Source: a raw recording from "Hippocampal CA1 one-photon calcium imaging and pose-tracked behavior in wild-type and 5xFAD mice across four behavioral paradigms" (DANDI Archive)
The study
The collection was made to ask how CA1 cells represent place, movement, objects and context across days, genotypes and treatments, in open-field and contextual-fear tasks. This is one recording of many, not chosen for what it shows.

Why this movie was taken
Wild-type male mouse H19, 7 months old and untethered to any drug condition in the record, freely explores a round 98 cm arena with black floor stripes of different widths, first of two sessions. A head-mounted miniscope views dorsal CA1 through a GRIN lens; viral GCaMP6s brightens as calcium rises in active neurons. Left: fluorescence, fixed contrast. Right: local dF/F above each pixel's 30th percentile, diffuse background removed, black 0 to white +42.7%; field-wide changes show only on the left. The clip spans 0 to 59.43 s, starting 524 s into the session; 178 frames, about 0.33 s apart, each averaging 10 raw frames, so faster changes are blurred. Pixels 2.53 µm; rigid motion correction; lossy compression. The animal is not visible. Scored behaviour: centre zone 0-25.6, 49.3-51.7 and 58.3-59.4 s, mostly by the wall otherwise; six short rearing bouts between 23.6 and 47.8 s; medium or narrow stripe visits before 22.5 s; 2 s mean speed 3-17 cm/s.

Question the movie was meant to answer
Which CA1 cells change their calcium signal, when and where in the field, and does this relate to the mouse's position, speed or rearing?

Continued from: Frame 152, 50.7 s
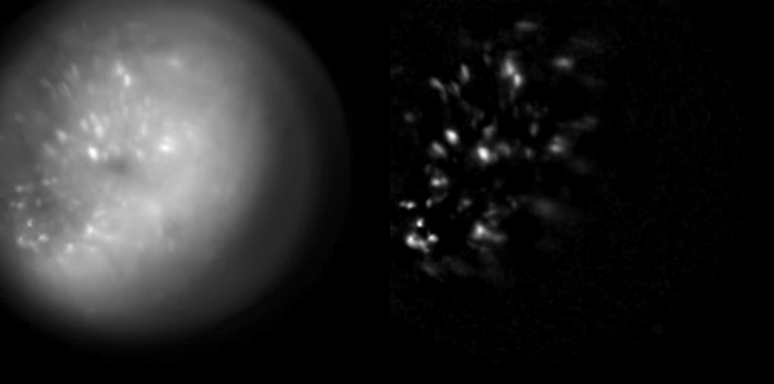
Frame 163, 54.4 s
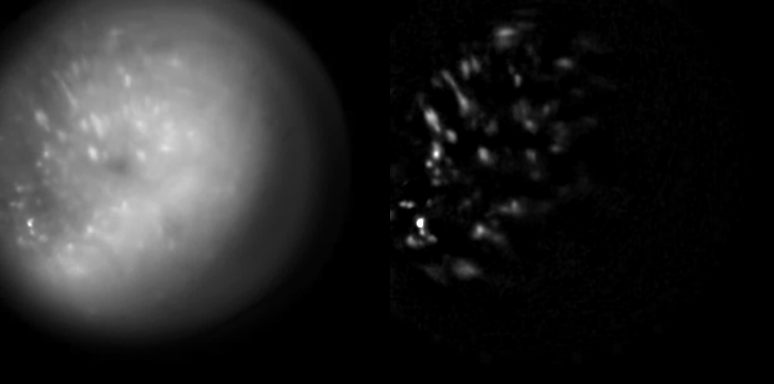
The CA1 subset recruited around centre-zone entry winds down as the mouse returns to the wall at 51.7 s, and another takes over. The soma left of the central cluster, the bright central-cluster soma and the upper-cluster pair all dim gradually. That timing fits a position signal, but slow calcium clearance hides when their bursting stopped.

The margin soma that saturated around 46.5 s bursts again, jumping by 52.4 s and saturating from 53.1 s. Its earlier burst began as a rearing bout started, but none is scored now, so its bursting does not require rearing. Left of the upper cluster, a soma already bright by 52.0 s gains a thin process that lengthens from 53.7 to 54.4 s. If it belongs to that soma, somatic calcium came first, as expected when somatic spikes invade a dendrite; an overlapping cell remains possible. A neighbouring elongated source strengthens from 53.1 s, and a compact soma below it switches on by 54.4 s. Lens aberration may exaggerate the elongated shapes, but cannot explain their staggered onsets. Weak signals also appear between the upper and central clusters. No rearing is scored, so rearing cannot account for this handover.

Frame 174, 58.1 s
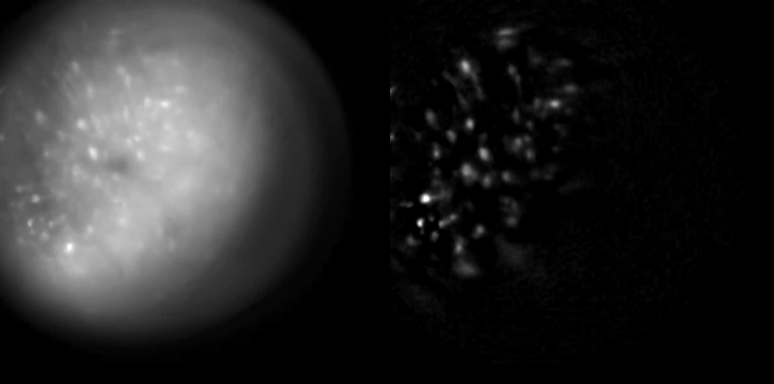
The CA1 population hands over while the mouse is mostly by the wall, and one margin soma bursts just before its scored return to the centre at 58.3 s. The saturated margin soma, the soma with the lengthening process and its neighbours dim gradually, as calcium clearance predicts. A soma on the far side of the central cluster is bright by 55.7 s and stays lit. Left of that cluster, separate spots at 55.1 s grow into a lobed patch that peaks around 56.7 s, probably several neighbouring cells with scattered light.

By 57.4 s a rod-shaped source forms beside the margin group, next to a soma lit since 55.7 s; it may be that soma's proximal dendrite or a second cell. By 58.1 s a margin soma, faint at 57.4 s, saturates with a short process, and a lower-edge soma strengthens, most clearly in raw fluorescence. This margin soma was lit at the start and burst near 19 s, both inside the centre zone, yet it stayed dark during the 49.3-51.7 s visit, so a place field covering only part of the zone is a possibility, not a finding.

Several central-cluster somata join. About five onsets fall in the second before entry, close to the clip's average of four, so entry brings no clear surge, and no rearing is scored here.

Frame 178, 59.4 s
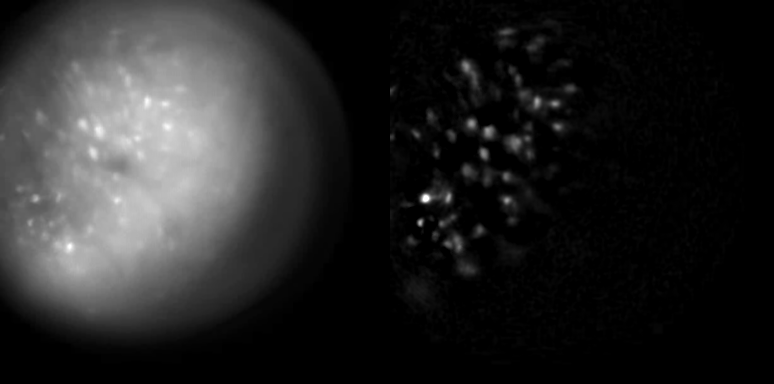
CA1 recruits a further subset around the mouse's return to the centre zone at 58.3 s, while the saturated margin soma stays bright, consistent with continued bursting or slow GCaMP6s decay. In the upper cluster, a soma beside an already active one climbs from 58.4 s and overtakes it by 59.4 s. A central-cluster soma, weak at 58.1 s, rises from 58.8 s, and another below the upper pair joins by 59.1 s. All three also brighten in raw fluorescence, so bursts driven by shared input are likely.

The far end of the margin soma's short process brightens into a compact spot from 58.8 s while the stretch between changes little. A second, neighbouring cell now looks likelier than a simple dendrite.

New cells appear both before and after this entry at about the clip's usual pace, so centre entry does not stand out as a trigger. Position or speed could contribute, but this clip shows turnover more securely than tuning, and no rearing explains this last handover.

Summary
CA1 neurons combine input from CA3 and entorhinal cortex, while inhibition keeps firing sparse. Spike bursts admit calcium, and GCaMP6s reports it with a quick rise and a decay that here usually takes 4-6 s to halve. A scattered minority of cells was active at any moment, and its membership kept changing: of 24 sources lit at 0 s and 32 at 16.8 s only nine were shared, and between 36.9 and 46.7 s only four.

Subsets replaced one another during centre-zone exploration (0-25 s), but many cells came back: more than half of the sources that brightened did so at least twice. A pair between the upper and central clusters was active in two waves, peaking near 25.5 s and 33.6-34.9 s, outlasting the exit from the centre. Near the wall, a large lower-edge source peaked around 40-41 s, a broader recruitment followed at 42-44 s, and a margin soma that had burst at 16.8 s fired steeply at 45.7 s and again at 52.4 s. Further sets appeared near 49-50 and 58-59 s.

The edge soma that was intensely bright early on declined slowly, with a renewed rise near 19 s, and is dim by 36.9 s, which argues against a permanently calcium-loaded cell. The opposite side of the field never resolved active somata; in another session of this mouse the same side was also silent, so lens, focus or expression is likelier than behaviour.

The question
Partly. The movie shows clearly which cells changed and when: compare the different active sets at 0, 16.8, 36.9, 46.7 and 59.4 s. Distant cells often switched on within the same second, favouring shared input over local spread. Neighbours lighting together may owe much to scattered light, since two-photon work found no anatomical clustering of place fields (PMC12933062).

No link to behaviour is established. About four onsets occurred per second, at 4.3 per second during the six rearing bouts and 4.0 outside them, no different from randomly shifted times, and the onset rate did not follow the 2 s mean speed. In another session of this mouse onsets were denser during rearing, so a modest effect is not excluded. The pair's first rise began before the first bout, and its second without rearing. The margin soma's burst at 45.7 s came within a frame of a bout's start, but its bursts at 16.8 and 52.4 s had none. Onsets around the two centre entries were near the average rate, and turnover continued inside the zone, so zone occupancy does not explain it. Position within the zone was not available.

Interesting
1. Several cells showed thin processes, but none brightened reliably before its soma. At 42.6 s two margin somata and their processes rose within one frame, and the branches at 9.4 s followed an earlier burst at the hub site. Spikes invading dendrites would fit, yet 0.33 s sampling cannot show where a burst begins. Sparse labelling with fast two-photon imaging of soma and dendrite would test it.

2. The pair between the upper and central clusters fell to about 40% of its first peak by 28.9 s, then rose again while the mouse was slow (3-4 cm/s) by the wall. Repeated bursting is very likely; its cause could be a place field, slow movement or a sustained internal state. Unsaturated traces, spike deconvolution and the tracked path over the whole session would separate these.

3. One margin soma was lit at 0 s and burst near 19 and 58 s, in or just before the centre zone, but stayed silent during the 49-52 s visit. A field covering part of the zone is one guess, chance another. Confidence is low. Many visits, compared with the tracked path and shuffled times, would test it.

